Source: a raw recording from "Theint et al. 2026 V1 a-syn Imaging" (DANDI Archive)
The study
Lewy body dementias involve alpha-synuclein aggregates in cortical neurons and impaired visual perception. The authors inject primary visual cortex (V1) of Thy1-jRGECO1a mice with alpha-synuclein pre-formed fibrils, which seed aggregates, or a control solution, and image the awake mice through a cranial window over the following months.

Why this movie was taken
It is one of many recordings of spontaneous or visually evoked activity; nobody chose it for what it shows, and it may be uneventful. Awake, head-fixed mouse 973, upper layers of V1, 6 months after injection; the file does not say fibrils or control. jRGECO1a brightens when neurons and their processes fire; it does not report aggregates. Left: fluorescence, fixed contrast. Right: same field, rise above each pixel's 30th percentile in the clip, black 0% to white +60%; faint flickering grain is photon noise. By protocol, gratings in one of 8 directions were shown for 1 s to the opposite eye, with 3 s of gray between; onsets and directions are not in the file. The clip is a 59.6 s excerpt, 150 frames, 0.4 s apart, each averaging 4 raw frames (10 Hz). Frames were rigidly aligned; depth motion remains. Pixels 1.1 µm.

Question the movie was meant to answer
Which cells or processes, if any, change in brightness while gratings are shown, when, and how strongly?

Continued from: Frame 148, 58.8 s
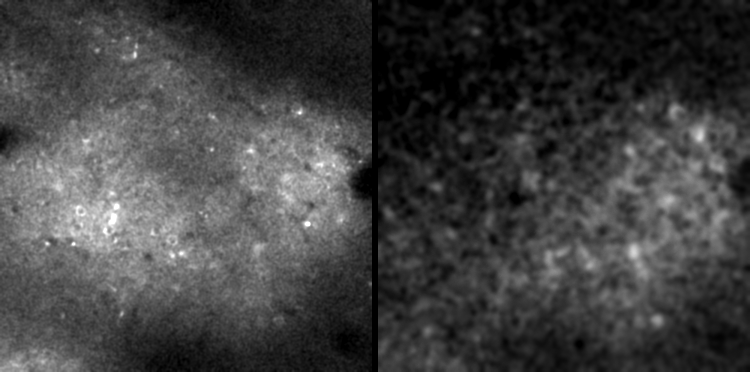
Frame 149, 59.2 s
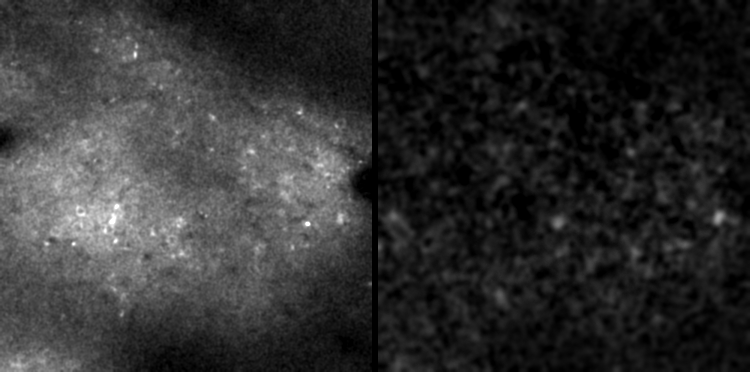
The shared drive ends and the neuropil signal mostly clears within 0.4 s, leaving two separate structures standing out. The rise falls from about 12% to 4% above rest, as expected when input stops and the sensor halves in about 0.11–0.18 s (PMC6181368). The structures near the right-hand vessel and the one beside the body below and right of centre lose most of their rise together, and a ring near the lower right dims in raw fluorescence with them. The left patch ring stays visible and the tissue texture is unchanged, so no depth shift is detectable.

Against the dim surroundings, a structure just right of the puncta patch rises to about +30% and one below the vessel, already raised at 58.8 s, stays near +35%. The first was also active at 32.4 s, so fresh spikes are the likelier cause; their decay should help tell.

Over the minute, most neurons fired in brief, shifting bursts without a grating rhythm. The exception is the central structure, whose onsets at 3.2, 7.2, 11.2, 15.2, 19.2, 27.2, 39.2, 47.2 and 55.2 s share one phase of the 4 s cycle. Its signal probably includes a response to gratings, strong for some presentations and weak or absent for others.

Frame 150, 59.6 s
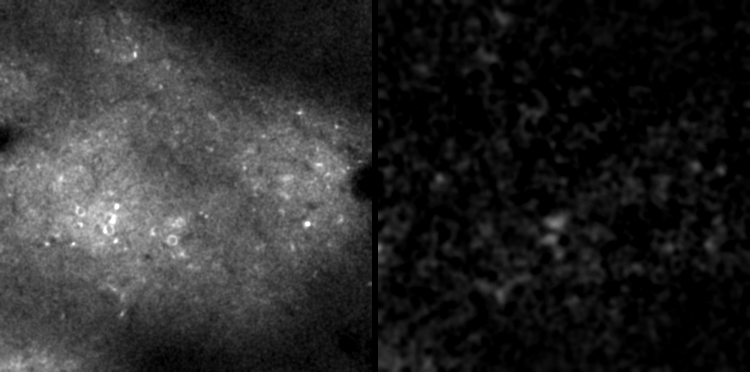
A small group of neurons or processes just right of the puncta patch is probably still active while the rest of the tissue dims further. The structure raised there at 59.2 s keeps roughly the same rise, about +30%, and looks broader. Just below it, the ring that fired at 14.0, 22.4 and 54.0 s gains a weaker rise and becomes much clearer in raw fluorescence. Its ring shape is faintly visible even when it is quiet and the tissue texture does not change, so weak firing of this probable soma explains the gain better than refocusing.

By 59.6 s the structure below the right-hand vessel has lost almost all its rise, an ordinary calcium clearance for jRGECO1a after a transient lasting about 0.8 s. The neuropil returns close to rest, so the last shared drive is over, and the group beside the patch is the only clear local activity left. Nothing in this frame ties it to a grating.

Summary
In upper V1, calcium enters neurons during spikes and strong synaptic input, so jRGECO1a reports both local firing and shared drive. Small sets of probable somata or processes fired in turn against dense neuropil. The central structure was active at 0.0 s and many times later. A ring just right of the puncta patch fired at 14.0 and 22.4 s and, with its neighbours, at 54.0 s; a ring beside the right-hand vessel fired at 12.4, 21.6 and 31.2 s, the last time almost alone.

Broad neuropil rises of about 7–13% peaked at 3.2, 6.4, 13–15, 29.6, 32.4, 34.8, 42.4, 44.8, 45.6, 52.4, 54.0 and 58.8 s, among others, separated by lulls, the deepest at 56.4–56.8 s. Several collapsed within 0.4 s. That needs no movement: in Thy1-jRGECO1a mice the sensor halves in about 0.11–0.18 s after visual responses (PMC6181368), and single structures here typically kept about a third of their rise after 0.4 s. A clear depth shift, seen in the texture between active structures, occurred at 2.8–3.6 s, and perhaps a small one at 7.6–8.0 s; smaller shifts could escape detection.

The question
Partly answered. One structure, near the centre, probably responds to gratings. Its onsets at 3.2, 7.2, 11.2, 15.2, 19.2, 27.2, 39.2, 47.2 and 55.2 s share one phase of the 4 s cycle. The stronger responses reach +50–60% and last about 0.8–1.6 s; others are weak, and it is silent at 31.2, 35.2, 43.2 and 51.2 s, as direction preference could produce. It also fires off the cycle at 50.0 and 52.0 s. The upper-right ring (4.0, 12.0, 20.4, 32.0 and 55.6 s) and a few weaker structures follow the cycle less securely. Most other strong transients, also near or above +60%, and the broad neuropil rises show no 4 s rhythm. Recordings from two other mice viewing gratings show it plainly: about 25–45% of their active structures were locked to 4 s, against about 8% here and 2–3% in this mouse's spontaneous recordings. Without onset times and directions, tuning cannot be judged, nor can any fibril effect.

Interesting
1. The central structure's rhythm suggests visual drive. The fine texture of the tissue also varied slightly with the 4 s cycle, so a small brain movement at each grating, or weak unmarked responses, could contribute; sideways position and the isolated stable punctum did not vary with it. Confidence in the rhythm is high, in visual firing moderate. Grating timestamps and a calcium-insensitive second label would settle it.

2. The body below and right of centre fired often: 21.2, 26.8, 33.2, 40.8, 42.4, 50.4, 52.4 and 57.6 s. It may be an unusually active neuron. Confidence that it fires: fairly high; that gratings drive it: low. Its timing against grating onsets and running would test this.

3. Structures just right of the patch were active in turn at 45.2–45.6 s, together at 54.0 s, and partly again at 59.6 s. They could share local input or include parts of one cell; their unequal decay argues mildly for separate units. Confidence is low to moderate. Faster imaging and correlations over many trials would test this.

4. The broad rises came irregularly, so arousal or running probably drives many of them. The missing rhythm is fairly sure, the cause is a guess. Pupil and running records would help.

